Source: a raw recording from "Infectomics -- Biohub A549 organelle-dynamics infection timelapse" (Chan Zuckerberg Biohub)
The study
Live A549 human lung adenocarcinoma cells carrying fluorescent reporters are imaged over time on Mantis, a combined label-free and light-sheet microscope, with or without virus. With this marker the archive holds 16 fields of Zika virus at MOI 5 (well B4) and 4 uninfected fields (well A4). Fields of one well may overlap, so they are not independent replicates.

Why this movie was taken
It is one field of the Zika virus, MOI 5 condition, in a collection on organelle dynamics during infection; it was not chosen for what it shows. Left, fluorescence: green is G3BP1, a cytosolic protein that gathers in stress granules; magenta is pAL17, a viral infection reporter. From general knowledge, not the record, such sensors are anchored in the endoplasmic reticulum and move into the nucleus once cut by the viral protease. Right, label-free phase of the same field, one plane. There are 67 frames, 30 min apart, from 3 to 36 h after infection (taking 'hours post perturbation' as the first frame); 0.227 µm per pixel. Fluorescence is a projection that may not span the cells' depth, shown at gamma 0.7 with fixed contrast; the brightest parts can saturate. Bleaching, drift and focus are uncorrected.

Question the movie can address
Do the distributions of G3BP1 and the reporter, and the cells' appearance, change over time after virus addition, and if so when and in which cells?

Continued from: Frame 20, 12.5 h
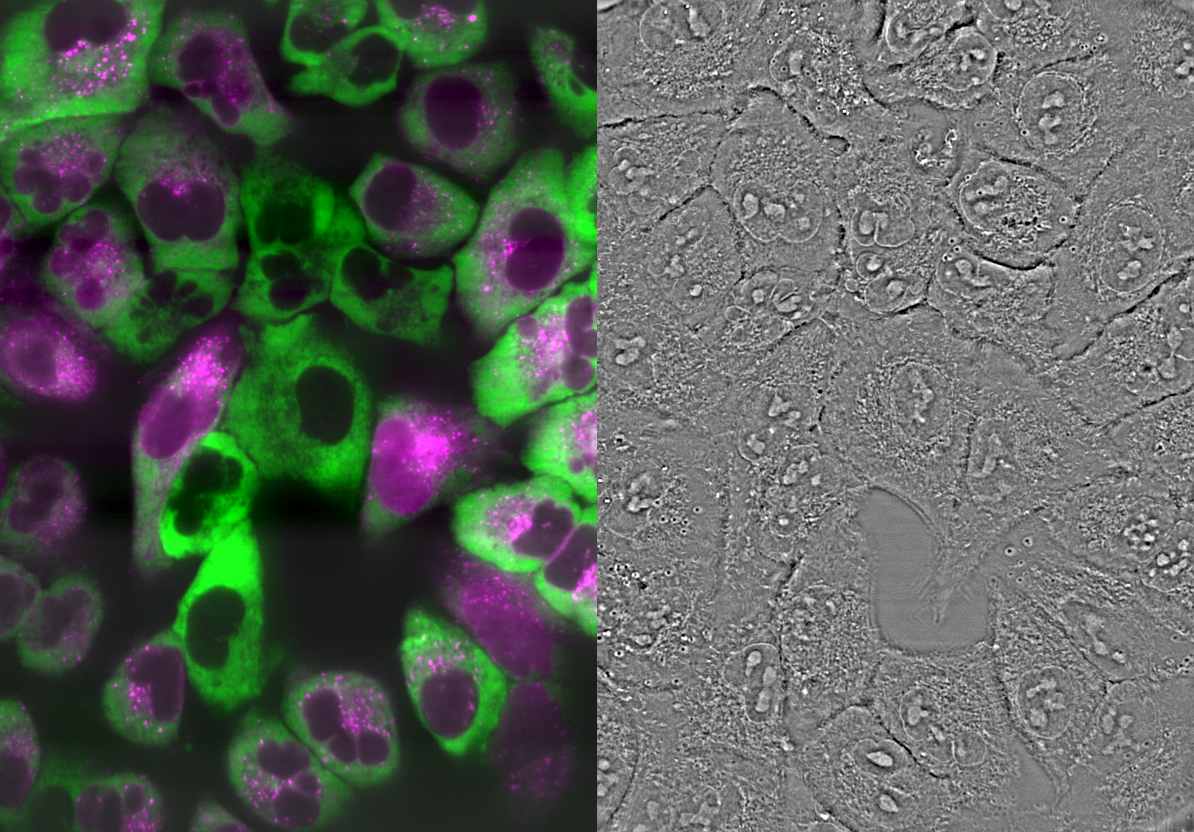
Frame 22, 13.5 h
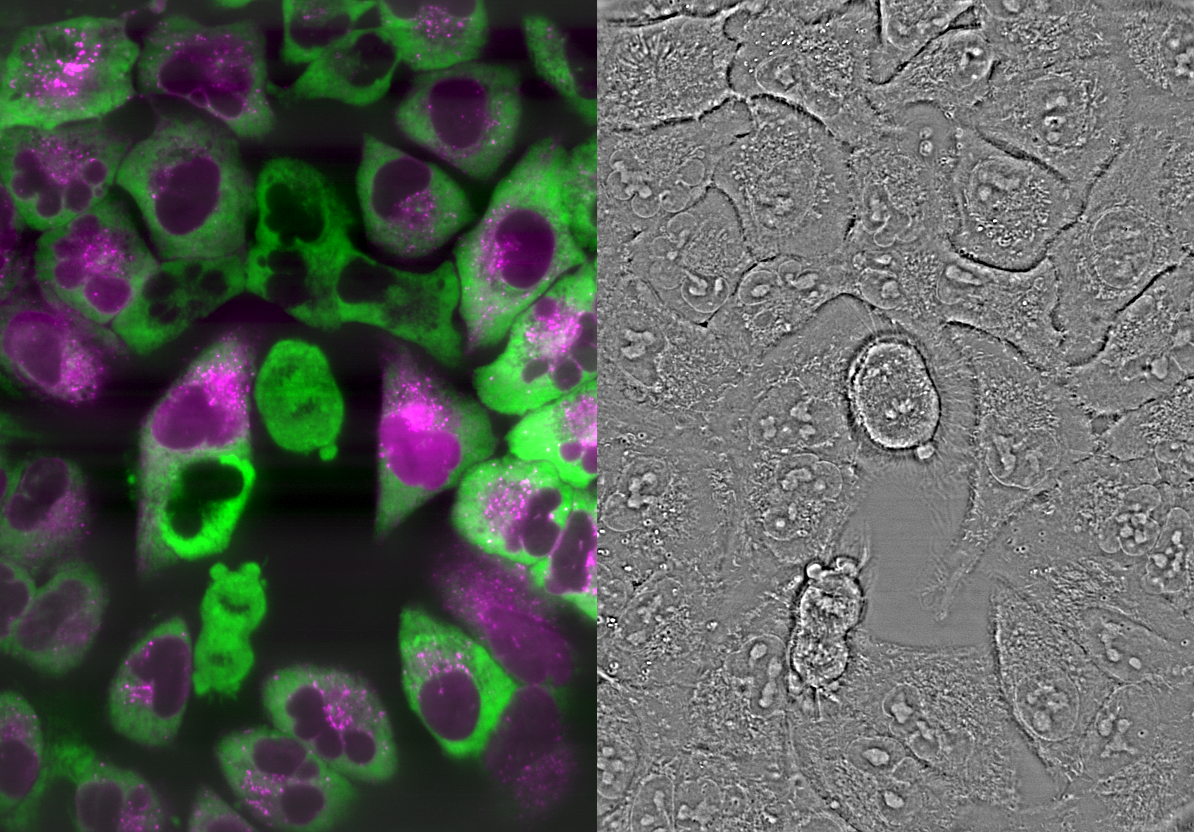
Two G3BP1-rich, low-pAL17 cells beside the central gap go through mitosis, so division still runs at normal speed here 13.5 h after virus addition. The lower one has a closed nucleus at 12.5 h, a G3BP1-poor chromosome bar across a rounded body at 13.0 h, and a waist between two chromosome masses at 13.5 h, as the contractile ring probably pinches it. The blebs at its ends fit ordinary cytokinesis, when cortical tension pushes out membrane, better than death. The upper cell loses its nuclear boundary and pulls in by 13.0 h, then rounds inside a fringe of retraction fibres; its patchy G3BP1-poor regions leave its exact stage unclear. At the upper left, a pAL17-bearing cell loses its clear nucleus by 13.5 h and has probably entered mitosis too.

The migrating cell's nucleus becomes notched beneath its puncta and its pAL17 rises by another fifth, to about three times the signal in its tail, while its nuclear G3BP1 haze falls. That pattern is import rather than thickness, and fits a sensor cut from the ER; a dengue study saw such translocation start near 8 h (PMC9640912). The elongated cell's nucleus stays level. G3BP1 forms no clear stress granules, even in the dividing cells.

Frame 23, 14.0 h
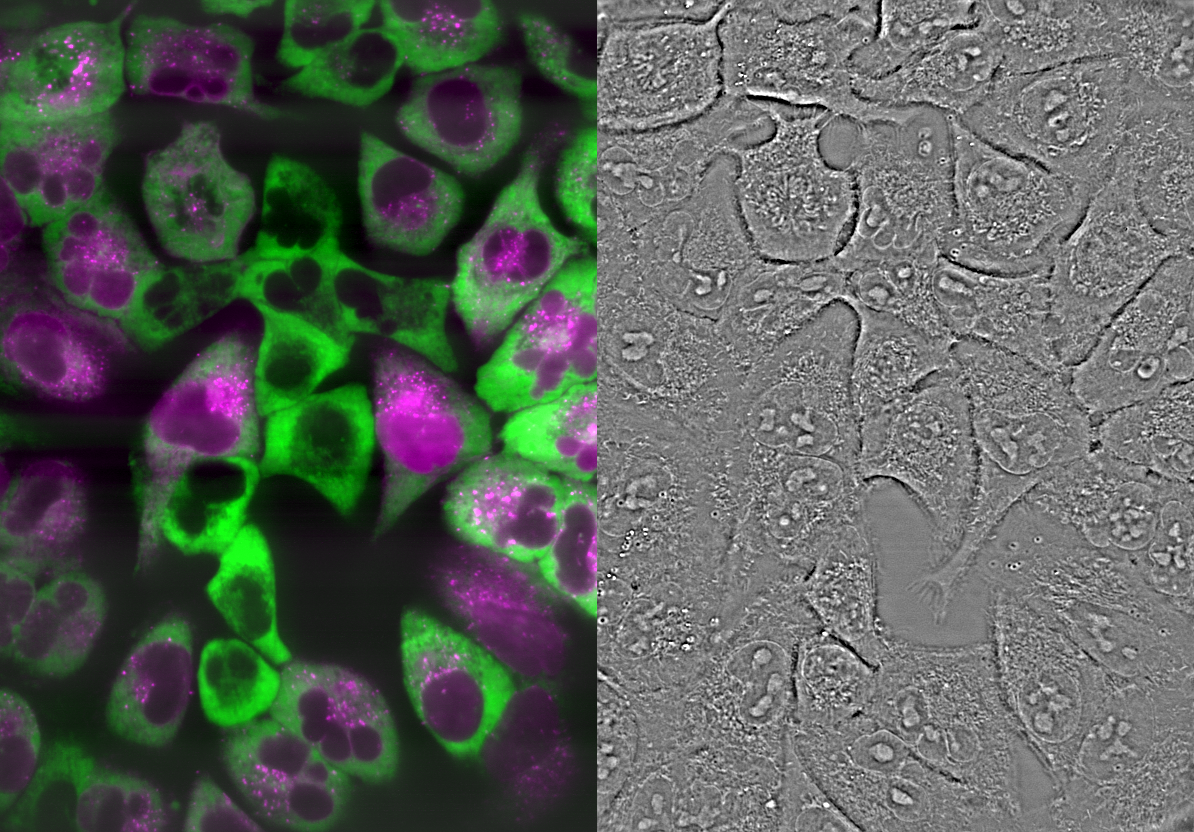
Both G3BP1-rich cells beside the gap finish dividing, leaving four daughters by 14.0 h, so chromosome segregation, cytokinesis and re-spreading still work here. Since the upper pair is already apart and flattened, the two G3BP1-poor patches in its mother at 13.5 h were probably separating chromosome masses in anaphase. All four daughters again have G3BP1-poor nuclei, but some boundaries are soft and the exclusion is incomplete. Young envelopes may still be clearing trapped cytosolic protein, though cytoplasm above and below could add to the haze.

In the upper left, another cell probably enters mitosis. G3BP1 floods its formerly clear nucleus, pAL17 puncta collect in the centre, and the cell pulls away from its neighbours, exposing gaps in phase. The corner cell beside it still lacks a clear, closed nucleus, so it has not visibly divided.

The migrating cell's nucleus loses its notch and rounds again, and its pAL17 climbs further, now evenly filling the nucleus. At the right, one cell's pAL17 puncta look fewer and larger, perhaps through clustering or fusion of vesicles. No clear stress granules form.

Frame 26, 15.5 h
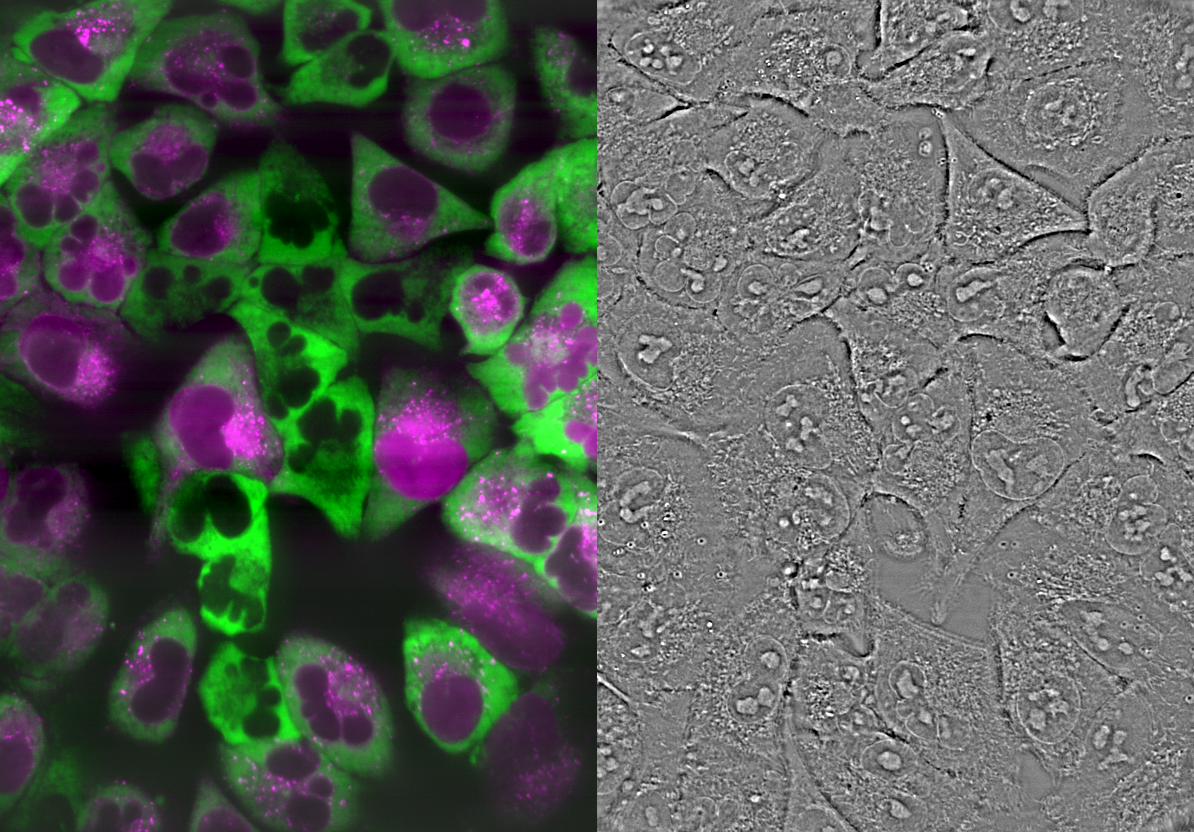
The sheet finishes three more divisions, so cell-cycle progression still works at 15.5 h. The two upper-left cells left unresolved at 14.0 h were both in mitosis: the corner cell has become two by 14.5 h, and its neighbour, rounded at 14.5 h, has two daughters by 15.0 h. At the right, a pAL17-bearing cell goes from a lobed, closed nucleus at 14.0 h to two rounded daughters joined by a thin neck at 15.0 h. By 15.5 h they are spreading, with puncta gathered over their nuclei.

The four daughters beside the gap clear G3BP1 from their nuclei, and their soft-edged outlines split into deep lobes from 14.5 h. Lobing therefore develops as nuclei re-form, perhaps because scattered chromosome groups swell within a shared envelope.

Nuclear pAL17 gain is no longer confined to one cell. The migrating cell's nucleus holds a high plateau, its elongated neighbour's nucleus now brightens too, and so do the nuclei of the multilobed cell at the right margin, ten hours after its own division and with no rise in its cytoplasm. Mitotic enclosure cannot explain that last case, so protease cleavage gains ground. No clear stress granules form.

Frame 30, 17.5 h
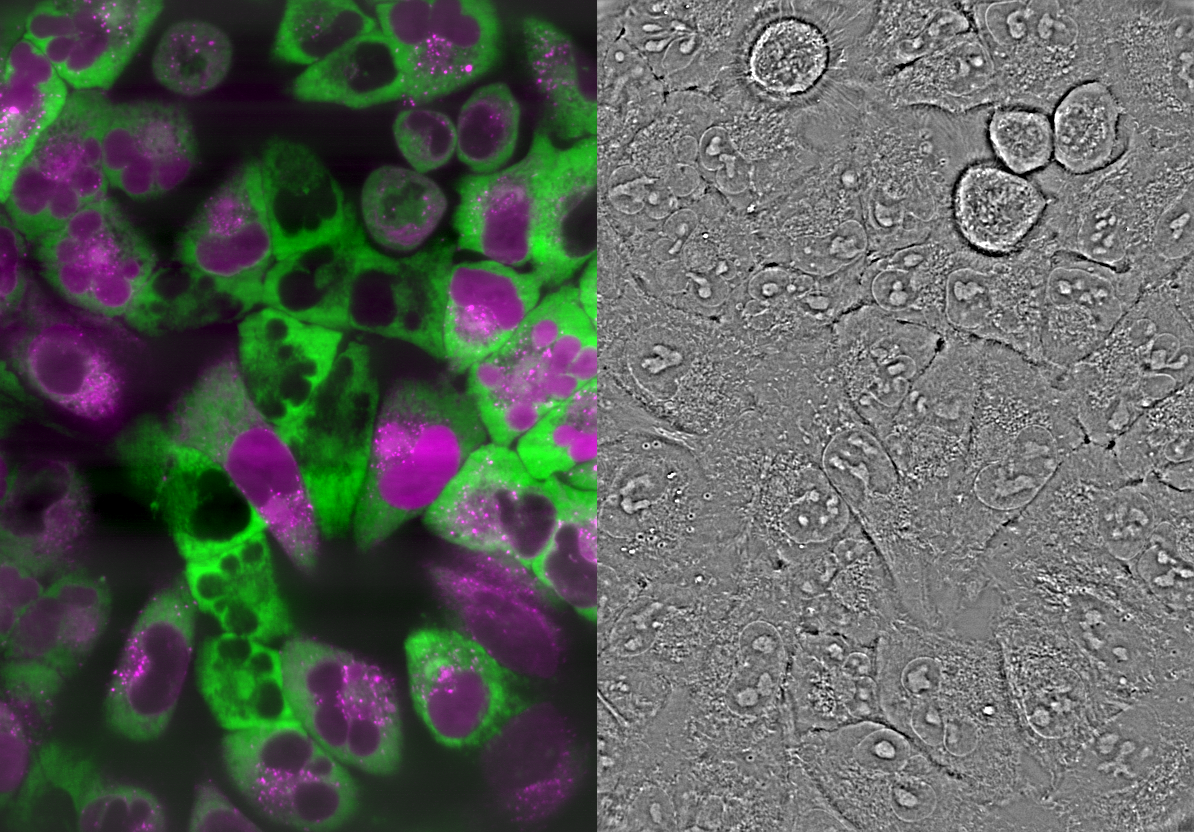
Nuclear pAL17 now rises in several cells at once, the pattern expected if viral protease is freeing the reporter. The multilobed cell at the right, the two multilobed cells at the upper left and the elongated cell all gain nuclear signal while the signal in the surrounding cytoplasm shows no matching trend. The upper-left cells last divided about six hours earlier, so enclosure during mitosis does not explain them. The elongated cell's nucleus also narrows, so compaction could contribute there, and the pair born at 15.0 h gains nuclear signal too, which is weaker evidence in recent daughters. The migrating cell, first to brighten, holds a plateau; the brighter part of its nucleus is a light-sheet band.

Mitosis continues alongside. In the upper right, a spread cell with a closed nucleus at 16.0 h rounds up by 16.5 h, pinches at 17.0 h and is two daughters by 17.5 h. The triangular cell below it withdraws its points and rounds, and an upper-left cell rounds inside a halo of retraction fibres. Both now have a G3BP1-poor ring around a G3BP1-filled centre, most likely chromosomes encircling the spindle and seen end-on, so death is less likely. G3BP1 still forms no clear stress granules.

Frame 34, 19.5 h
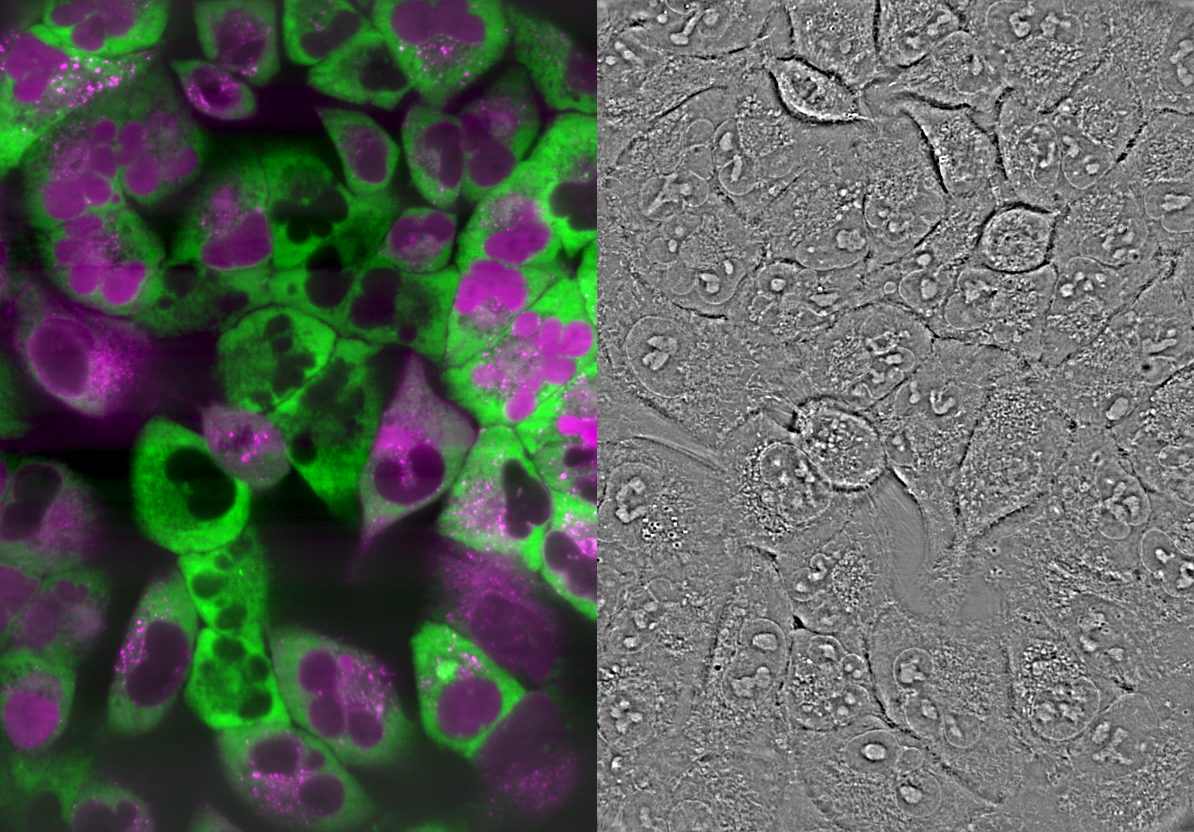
The elongated cell beside the gap enters mitosis, showing that its nuclear pAL17 was soluble. Its bright nucleus is intact at 18.5 h; by 19.0 h the boundary has gone and signal spreads through the cell, and by 19.5 h the cell is round with puncta gathered centrally. Envelope breakdown explains this, and soluble reporter is what cleavage from a membrane anchor would leave. The neighbouring migrating cell also loses nuclear pAL17 between 19.0 and 19.5 h as its cytoplasm brightens, but its nuclear region still excludes G3BP1. Mitotic entry or leakage of a small reporter through a failing envelope are both possible. The nuclear rise is not just a prelude to mitosis: the multilobed cells at the right and upper left keep gaining nuclear pAL17 with their envelopes closed.

The triangular and upper-left cells divide by 18.5 h, confirming mitosis. In a lower-right cell, G3BP1 gathers from 18.0 h into one persistent patch beside the nucleus. That is the first local enrichment, but not the scattered granules of a typical stress response; locally thick or crowded cytoplasm could also explain it.

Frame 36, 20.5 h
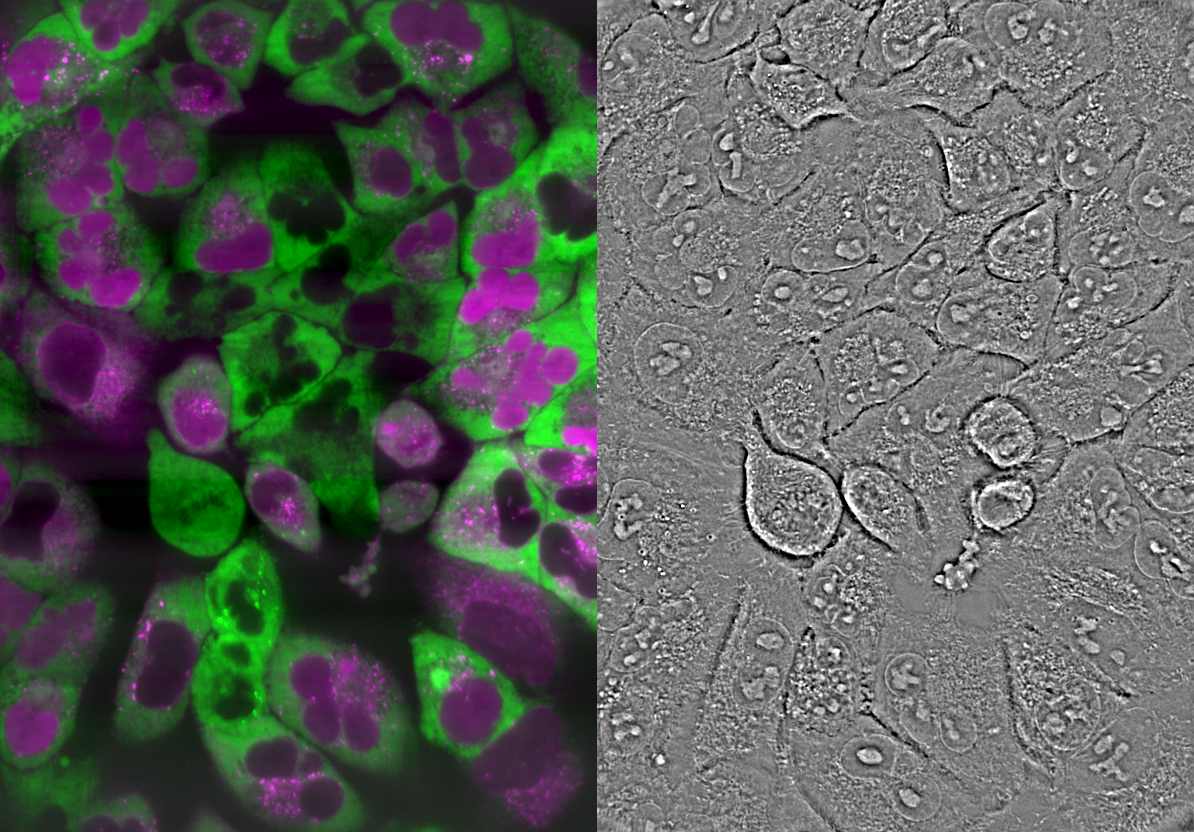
The first convincing G3BP1 condensation now appears, in two adjoining G3BP1-rich cells below the gap. Scattered bright foci form by 20.0 h and grow coarser and brighter around the nuclei by 20.5 h, while the rounded nuclear lobes become irregular and phase shows coarsely granular cytoplasm. Stress granules are likely, perhaps from PKR sensing viral RNA, but general injury could also condense G3BP1. With little pAL17, these cells cannot show whether infection is the cause.

Division continues beside them. The elongated cell is two rounded daughters by 20.0 h, and both regain nuclear pAL17 by 20.5 h, consistent with rapid re-import or enclosure of soluble reporter. The migrating cell rounds up around a G3BP1-poor bar, probably its metaphase plate, then divides, so its nuclear pAL17 loss at 19.5 h was mitotic entry rather than damage. Its retracted tail breaks into beads. A third, G3BP1-rich cell loses its nuclear boundary and rounds, probably entering mitosis.

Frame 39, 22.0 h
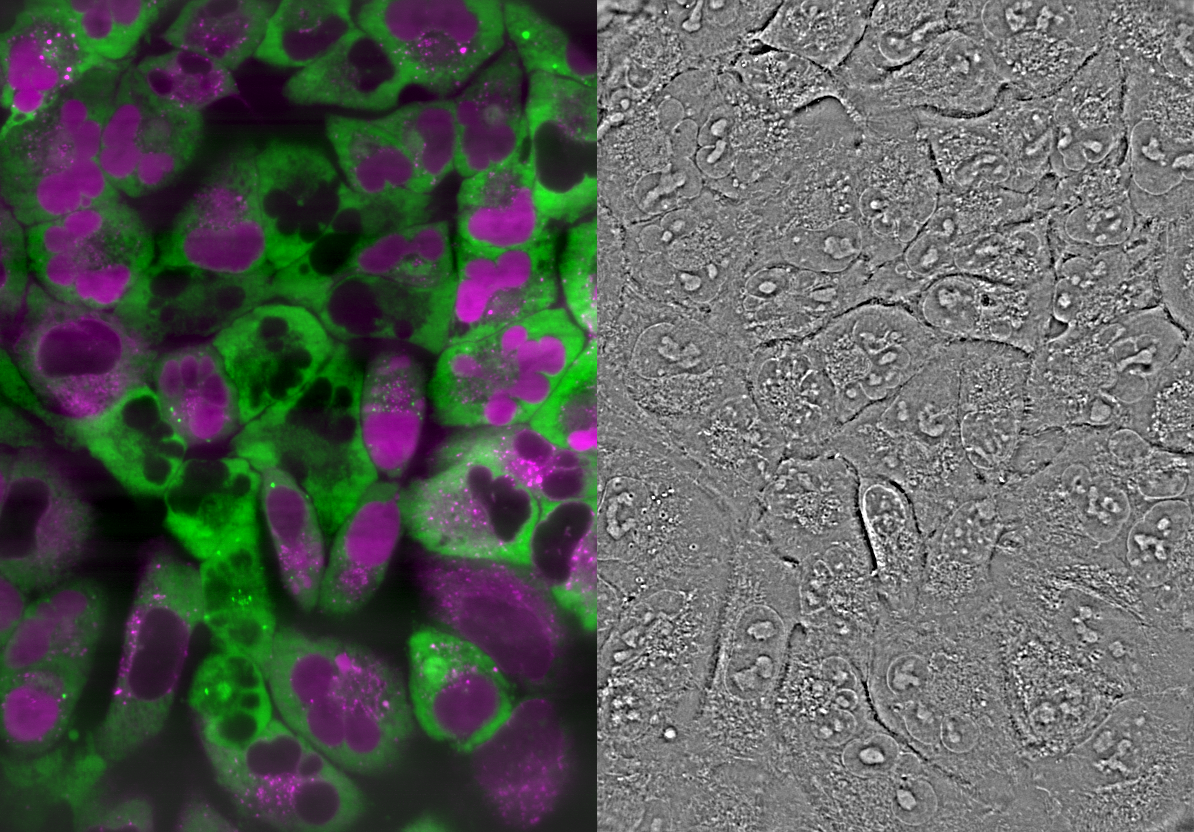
The two cells with G3BP1 granules partly reverse their response, which favours stress granules over terminal injury. In the upper one, coarse foci shrink to scattered small dots by 22.0 h as G3BP1 returns to the diffuse pool; the lower keeps coarser aggregates. Both remain attached. Granules dissolve when translation recovers, probably as stress kinase signalling falls, but virus need not be the trigger. A few tiny G3BP1 foci also appear in recently divided, pAL17-bearing cells beside them; these could be small granules or vesicle-associated signal.

The rounded G3BP1-rich cell was indeed in mitosis: it is two blebbing daughters by 21.0 h, which spread by 21.5 h with G3BP1-poor nuclei that become lobed, and no obvious granules.

The migrating cell's daughters elongate and rebuild bright nuclear pAL17 within 1.5 h. Such fast refilling fits re-import of reporter already freed before division, so it does not show new cleavage. In the undivided multilobed cells at the upper left and right, by contrast, the cytoplasm loses pAL17 while their nuclei stay bright, and about half of the reporter-bearing nuclei measured now outshine their cytoplasm. That shift from cytoplasm to nucleus is what cleavage predicts.

